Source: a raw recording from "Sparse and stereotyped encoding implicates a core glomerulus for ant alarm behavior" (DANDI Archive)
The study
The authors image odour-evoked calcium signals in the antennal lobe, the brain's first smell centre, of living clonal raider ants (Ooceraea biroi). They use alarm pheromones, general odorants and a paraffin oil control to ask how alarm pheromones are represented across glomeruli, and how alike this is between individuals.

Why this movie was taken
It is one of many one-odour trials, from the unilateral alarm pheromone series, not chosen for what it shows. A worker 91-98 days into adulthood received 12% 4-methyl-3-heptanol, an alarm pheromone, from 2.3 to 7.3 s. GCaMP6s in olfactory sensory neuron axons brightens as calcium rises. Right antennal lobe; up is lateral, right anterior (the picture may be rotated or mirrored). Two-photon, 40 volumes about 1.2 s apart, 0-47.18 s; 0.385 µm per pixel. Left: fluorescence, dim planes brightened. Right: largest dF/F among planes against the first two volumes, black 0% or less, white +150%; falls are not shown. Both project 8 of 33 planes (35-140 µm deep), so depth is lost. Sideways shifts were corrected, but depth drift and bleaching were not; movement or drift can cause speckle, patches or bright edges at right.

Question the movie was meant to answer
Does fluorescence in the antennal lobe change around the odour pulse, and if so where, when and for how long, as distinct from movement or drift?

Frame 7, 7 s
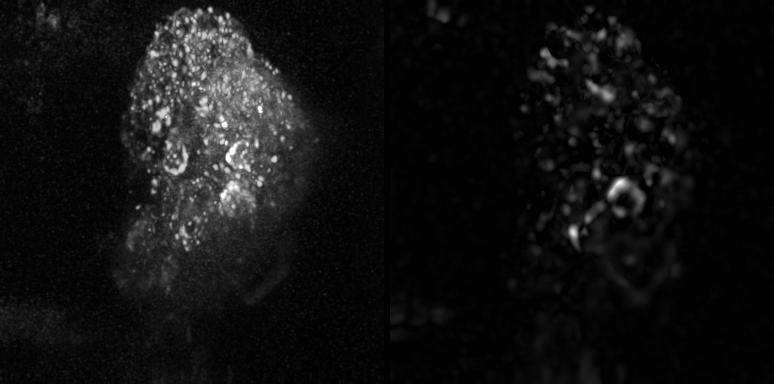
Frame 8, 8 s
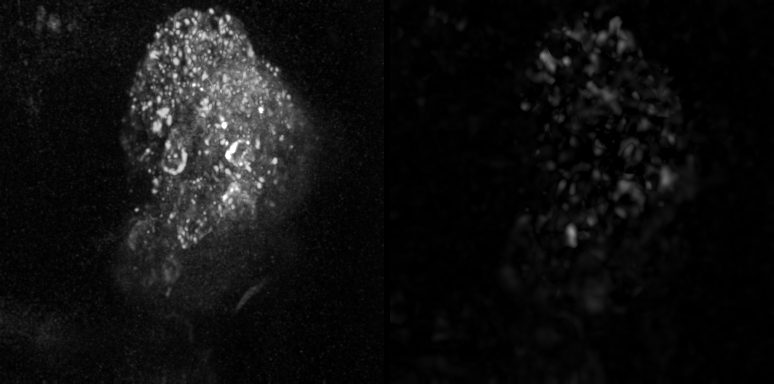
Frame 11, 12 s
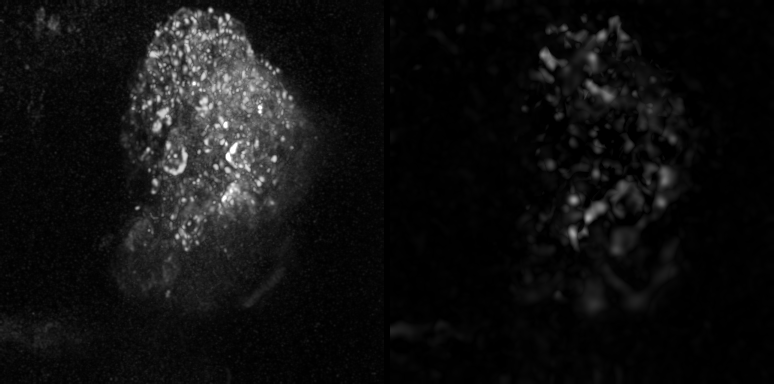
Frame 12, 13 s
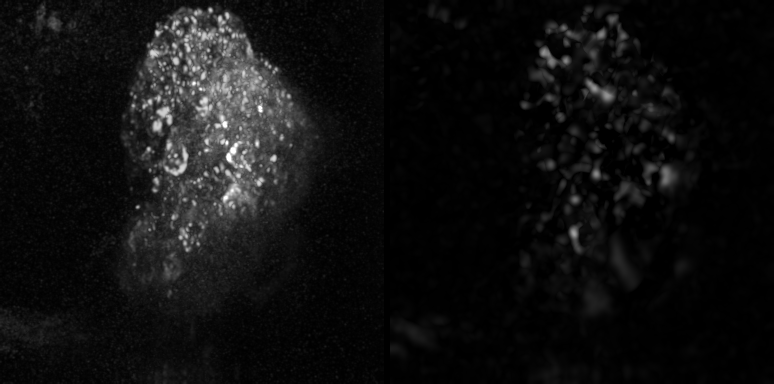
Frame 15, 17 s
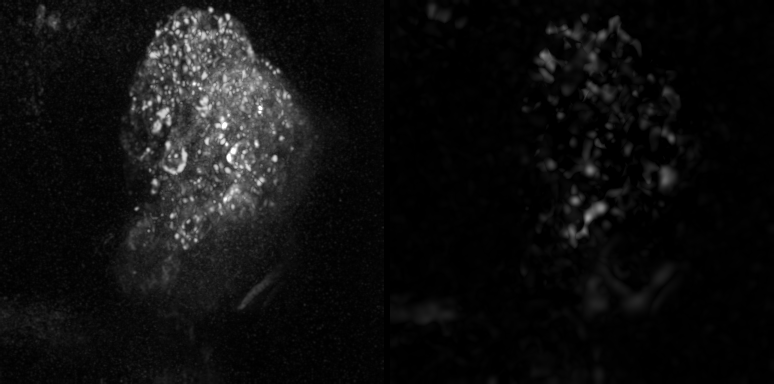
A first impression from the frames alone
A single small site stays raised for tens of seconds after a 5 s alarm pheromone pulse. The patch stays near its plateau until about 25 s and is still clearly above its pre-7 s level at 47 s, through many tissue shifts. GCaMP6s clearance alone usually takes seconds, so continued axon firing, lingering odour or slow clearance is needed. A lasting trace in one glomerulus could support a sustained alarm state, but that is a guess. A slow depth drift starting at the same moment is a weaker rival, because the patch is bright in arrangements where it was earlier dark.

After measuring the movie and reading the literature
An ant alarm-scent response that outlasts the puff
In two of two trials of one ant, a small spot about 6 µm across in its first smell centre brightened after a 5 s puff of an alarm scent, stayed bright until roughly 20-25 s and then faded, but why it lasts so long was not tested.

Two tests this finding needs could not be run: a paraffin oil control, and a measure of odour left at the antenna. No cause is therefore shown for the length of the response.

What is seen is narrower but sound. In 2 of 2 heptanol trials of one ant, a spot about 6 µm wide near the lobe's edge brightened by about 7.3 s, held a plateau to roughly 20-25 s, then declined. It lies within about 5 px of the place predicted by local registration. None of 1500 random lobe points per movie has as large a step, and removing ten whole-lobe motion components leaves it.

Several measurements cut against the first reading. The site is not single: 3 of 5 timed sites in the movie start at frames 7-8. The signal at 47 s is insecure: 57% of plateau in the dF/F panel, but 28% (13-43%) in local contrast, with 13.6% of random points drifting up as far. In the repeat only 13% remains. Nor is the site clearly special: its half-time in the repeat, 31.5 s, overlaps the deep patch's. My earlier argument that a faster neighbour rules out slow indicator clearance failed in the left panel, so clearance is only disfavoured. A site in the ketone trial halved by 17-18 s, but under an unknown odour course.

Projection could shape this. The right panel takes the largest change among eight planes, which favours rises and can join different planes; depth shifts could feed it, and only two volumes set its baseline. The left panel, a maximum of fluorescence needing no baseline, also shows the step, so the dF/F calculation did not create it. Depth movement can affect both panels, and the late tail may come from it. A single-plane trace was not possible.

The likeliest cause is late or lingering odour, or an odorant holding its receptor on (inferred). Of 23 chosen sites in 6 movies, 15 started at frames 6-8, well after nominal onset, but 7 started at frames 10-12. The companion paper also takes frames 9-14 as peak.

In flies, receptor-axon calcium outlasting odour, minutes-long receptor firing and calcium outlasting voltage are in print. The nearest paper opened, PMC11265976, says it plots time courses of two alarm glomeruli including the earlier ants; the source was not readable. What is left is one measured example in one ant. Identity with PG_a and any lasting alarm state are untested.

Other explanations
1. Depth drift or motion. For: whole-lobe motion components alone explain 73% (main) and 77% (repeat) of variance with 10 components, although these may absorb slow trends. Against: the step remains, the ring is flat, and the site recurs. Under 10% for the plateau; about 50% for main's residue after 40 s.
2. Late or lingering odour. For: 15 of 23 chosen sites across 6 movies cross threshold at frames 6-8, 3.5-6 s after nominal onset; against a common lag, 7 cross at frames 10-12 and 1 could not be timed, some in moving tissue. The companion method also averages frames 1-5 as baseline and 9-14 as peak. Leading cause, unmeasured.
3. Slow calcium or indicator clearance. Against: a ketone-trial site (292,156) halves by 17-18 s in both panels, but from an unknown odour course. My earlier neighbour comparison in rec_15995433 (257,194) fails: 19.4 s in the dF/F panel, not reached by 48 s in the left panel. So this is not excluded.
4. Odorant holding its receptor on: known in flies (PMC4735300); not excluded.
5. Off-response, as the rise coincides with nominal pulse end: not excluded, though the companion treats this window as the odour response.
6. Projection: see full report.

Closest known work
Nearest: PMC11265976 (opened): same species, indicator line and pheromones; time series and frames 6-40 area in alarm-sensitive glomeruli. In the passages read it notes slower decline only for 3-hexanone in PG_b. What is left as new: one mapped example, in two trials of one ant at 12% heptanol, with plateau and fade measured.
PMC5960692 (opened): Drosophila receptor-axon calcium includes 'prolonged' responses outlasting a 10 s odour, most at baseline within the 20 s recording. Same phenomenon, shorter, other insect and odours.
PMC4735300 (opened): Drosophila receptor neurons fire for minutes after 0.5 s of certain odorants; electrophysiology, not ant or pheromone.
PMC4994068 (opened): at higher odour strength Drosophila presynaptic GCaMP6f is 'dramatically sustained' beside sharp voltage responses, so long calcium need not mean long firing.

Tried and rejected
Neighbour-patch argument against slow clearance: withdrawn, as the left panel does not reproduce it. 'Every response starts at frames 7-8': withdrawn; 15 of 23 sites at frames 6-8. Motion-matched frames: best matches usually correlated only 0.2-0.7, too weak to decide. Central ring (235,190) and speckle (183,231): flicker from frame 3, or climb to the end, so motion or drift. Exponential fits (45 s main, 16 s repeat) disagree and are not used. Ketone movie: local registration is inconsistent at the edge site, so absence there is weak. rec_15993948 and rec_16001472 rise again late, rec_15993948 with visible movement bands. Cross-ant matching of the site was not attempted.

